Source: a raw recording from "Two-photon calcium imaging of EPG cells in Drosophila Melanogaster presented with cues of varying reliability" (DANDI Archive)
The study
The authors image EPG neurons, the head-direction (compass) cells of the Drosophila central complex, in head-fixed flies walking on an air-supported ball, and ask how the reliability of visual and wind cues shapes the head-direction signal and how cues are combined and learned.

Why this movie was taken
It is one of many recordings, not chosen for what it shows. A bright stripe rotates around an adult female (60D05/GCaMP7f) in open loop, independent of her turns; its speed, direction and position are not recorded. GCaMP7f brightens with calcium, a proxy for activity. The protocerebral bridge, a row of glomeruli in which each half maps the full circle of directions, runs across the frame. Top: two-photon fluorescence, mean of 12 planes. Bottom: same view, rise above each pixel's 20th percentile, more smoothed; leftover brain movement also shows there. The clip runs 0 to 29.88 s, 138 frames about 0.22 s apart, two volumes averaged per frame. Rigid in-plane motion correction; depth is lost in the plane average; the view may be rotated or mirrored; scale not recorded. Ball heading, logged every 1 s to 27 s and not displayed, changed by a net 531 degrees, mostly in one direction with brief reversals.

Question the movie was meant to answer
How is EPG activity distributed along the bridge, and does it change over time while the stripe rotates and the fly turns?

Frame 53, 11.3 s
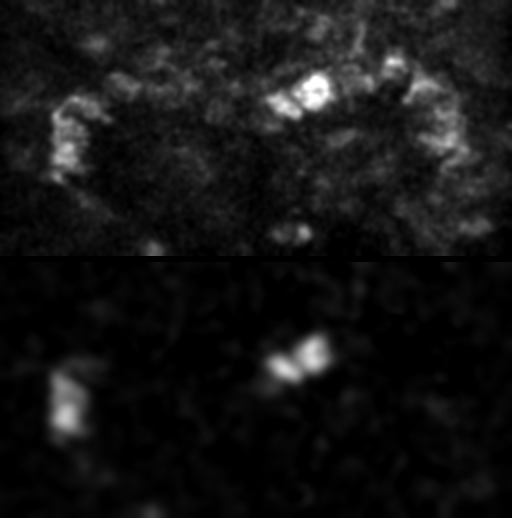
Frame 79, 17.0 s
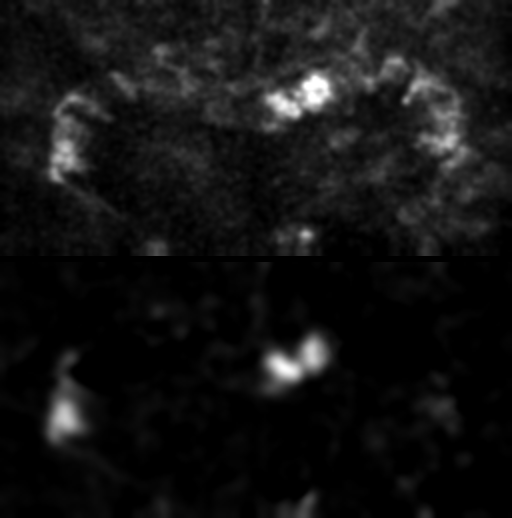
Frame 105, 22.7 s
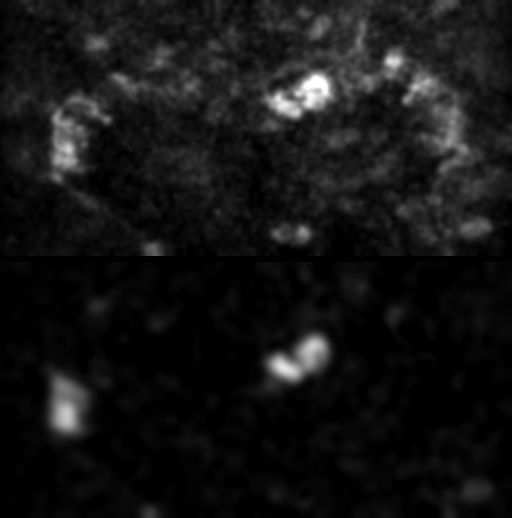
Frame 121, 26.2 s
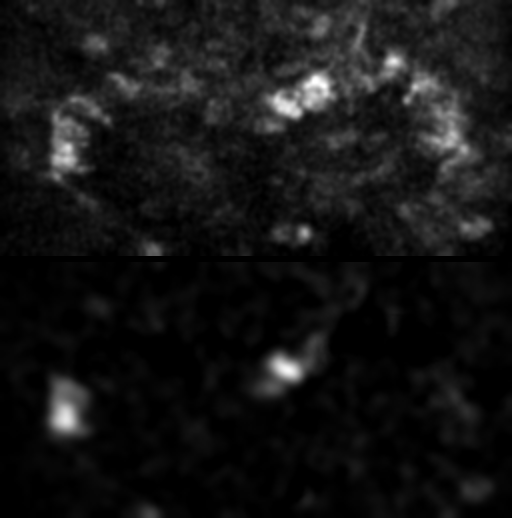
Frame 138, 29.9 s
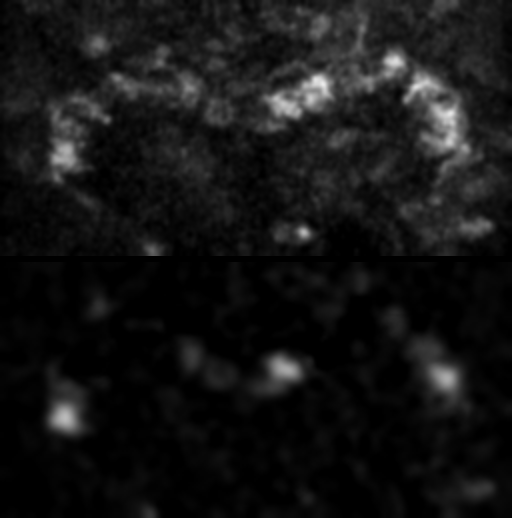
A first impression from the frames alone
The compass rhythm stays fixed while the route of the bump changes from forward circling to retreat or splitting. Seen: the third-glomerulus bursts keep a period of about 1.9 s throughout. Earlier returns at 8.5 and 12.6 s run forward through the second half's outer limb with a first-half midline copy. At 23.8 s the second, third and fourth glomeruli are active with only a weak outer limb, and by 24.6 s the medial pair leads. At 25.5 s activity sits both in the inner glomeruli and at the outer tip, with a gap between them. At 29.9 s a forward handover is visible again. Known: in ring-attractor models a bump driven by a moving input can follow it, slip or jump. Inference: the EPG network may be entrained once per stimulus cycle without being carried round the circle each time, so timing and net number of turns come apart. Retreats cluster between 23 and 28 s, which hints at a change of state rather than random failure.

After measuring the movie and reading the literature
Fly compass keeps the beat without always circling
While a bright stripe circles a fly, activity in her compass neurons keeps a regular beat, yet in 2 of 15 cycles here it swings back the way it came instead of completing the circle.

Two tests that would settle the cause could not be run: stripe position is not recorded, and only plane-averaged frames were supplied.

EPG neurons hold a bump of activity that stands for heading, with a full copy of the circle in each half of the protocerebral bridge. A bump that follows a circling stripe should sweep along both halves and start again once per stripe turn.

What is seen: 16 onsets of the third glomerulus fit a period of 1.903 s with residuals of 0.10 s or less. Most cycles carry the bump once round. In 2 of 15, at 22.9-24.8 and 24.8-26.7 s, each half separately gives about zero turns, in all 500 bootstraps. Two or three more cycles are ambiguous. In the two retreat cycles L7 leads L8, reversing the usual order, although only one of the leads exceeds a frame. At 25.5 s inner glomeruli and outer tip are active together. The first reader's observation holds. A change of state is not established.

It repeats: 3 of 5 cycles in the same fly at about 62 deg/s and 5 of 7 in fly 68 at about 93 deg/s give almost no net turn. It is absent in 0 of 2 cycles at about 31 deg/s in the same fly, where the bump circles fully, and doubtful in a third fly (1 of 2). A simple speed limit does not fit these counts.

Could the processing have made it? Residual in-plane motion is small. Averaging two volumes blurs about 41 deg of stripe motion per frame, and the 12-plane mean hides depth. A simulated dim forward bump is mis-scored in 6-12% of cycles, about as often as the two firm cases in the main movie; the higher counts in two slower movies make this unlikely as the whole account. Each clip is a 30 s excerpt, so clustering in time cannot be judged.

My reading, which is inference, is uneven visual drive: where the drive weakens, the bump re-forms by either way round. The shrinking population vector at 62 deg/s fits. Fly 68 fits less well: most of her reversals keep their amplitude, and several run near the stripe's speed, which a reversing stripe would also give, against Methods. Her heading was constant in two reversals, so turning alone is not the cause.

The nearest paper I opened is the source, which describes this experiment only in Methods for Extended Data Fig. 7, not viewable here. Four key earlier papers were closed to me, so the literature check is incomplete.

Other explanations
1) Two competing inputs, phase trapping (about 15%): a held bump plus a rotating visual drive oscillates if the held part is larger. For: orbit centre on PC2 is +3.5 to +5.8 in the last four full cycles, lower before. Against: two of those four cycles are not retreats (21.1 s forward, 26.7 s ambiguous), and the predicted shift is the same as for uneven drive.

2) Stripe reversed or oscillated (about 15%). For: no stripe log; fly 68's zigzag is nearly symmetric and several of its reversals run at 98-122 deg/s, close to its fitted 92.9 deg/s. Against: Methods describe rotation at 30-200 deg/s; main-movie timing stays regular through the retreats.

3) Dim forward bump mis-scored, with indicator decay and frame averaging (about 12% for the main movie, less for the others). For: 6-12% false score. Against: reversed L7-L8 order (one of two leads exceeds a frame), agreement of halves, larger counts in two other movies.

4) The fly's turning alone (about 5%). For: turning alternates late in the clip near the stripe period (permutation p < 0.001, but logged at 1 s, beyond Nyquist, so possibly aliased). Against: steps at most about 70 deg; fly 68 reverses about 155 deg twice with constant heading.

5) General speed limit: low. 0 of 2 cycles at 31, 3 of 5 at 62, 5 of 7 at 93, 2 of 15 at 189 deg/s.

6) Change of state at 23-28 s: not supported. 7) Brain motion: not supported.

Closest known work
Nearest opened: PMC12321575 (source; passages read). Same data and ring attractor with learned visual weights; the bump sometimes follows and sometimes ignores +/-120 deg cue shifts. It differs: abrupt shifts, no count of turns under continuous rotation in the text read.

PMC10354184 (passages read): monarch central-complex units with a virtual sun revolving at 20-80 deg/s; velocity changes tuning. It differs: single-unit tuning, no bump, no turn count.

What is left as new: near-zero turns per cycle, at a kept period, in the EPG population.

Not openable: PMC4704792, PMC8115876, PMC7753972, PMC7507644. Kim et al. 2017 (Science) seen only as a reference; bump jump versus flow is recalled, not checked. Abstracts only: PMC5529380, PMC5306390, PMC5440168.

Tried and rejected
R2 re-activation as a marker of backward travel: also seen in forward cycles (0.39-0.96). State change from PC2 or outer-limb decline: trend only. Heading as driver: too small, and logged too coarsely. Reversals in the last second of a check (29.0-29.9 s): smoothing edges, ignored. In rec_15982072 the halves disagree by one turn in total (-676 vs -1039 deg), so at least one crossing is ambiguous. In fly 68 the remaining 2 of 7 cycles are about +0.6 and -0.8 turn, so its net direction is not consistent, and the harmonic fit is moderate (r2 0.50). Stripe speed not assigned. Full-rate volumes and stripe alignment could not be tested.

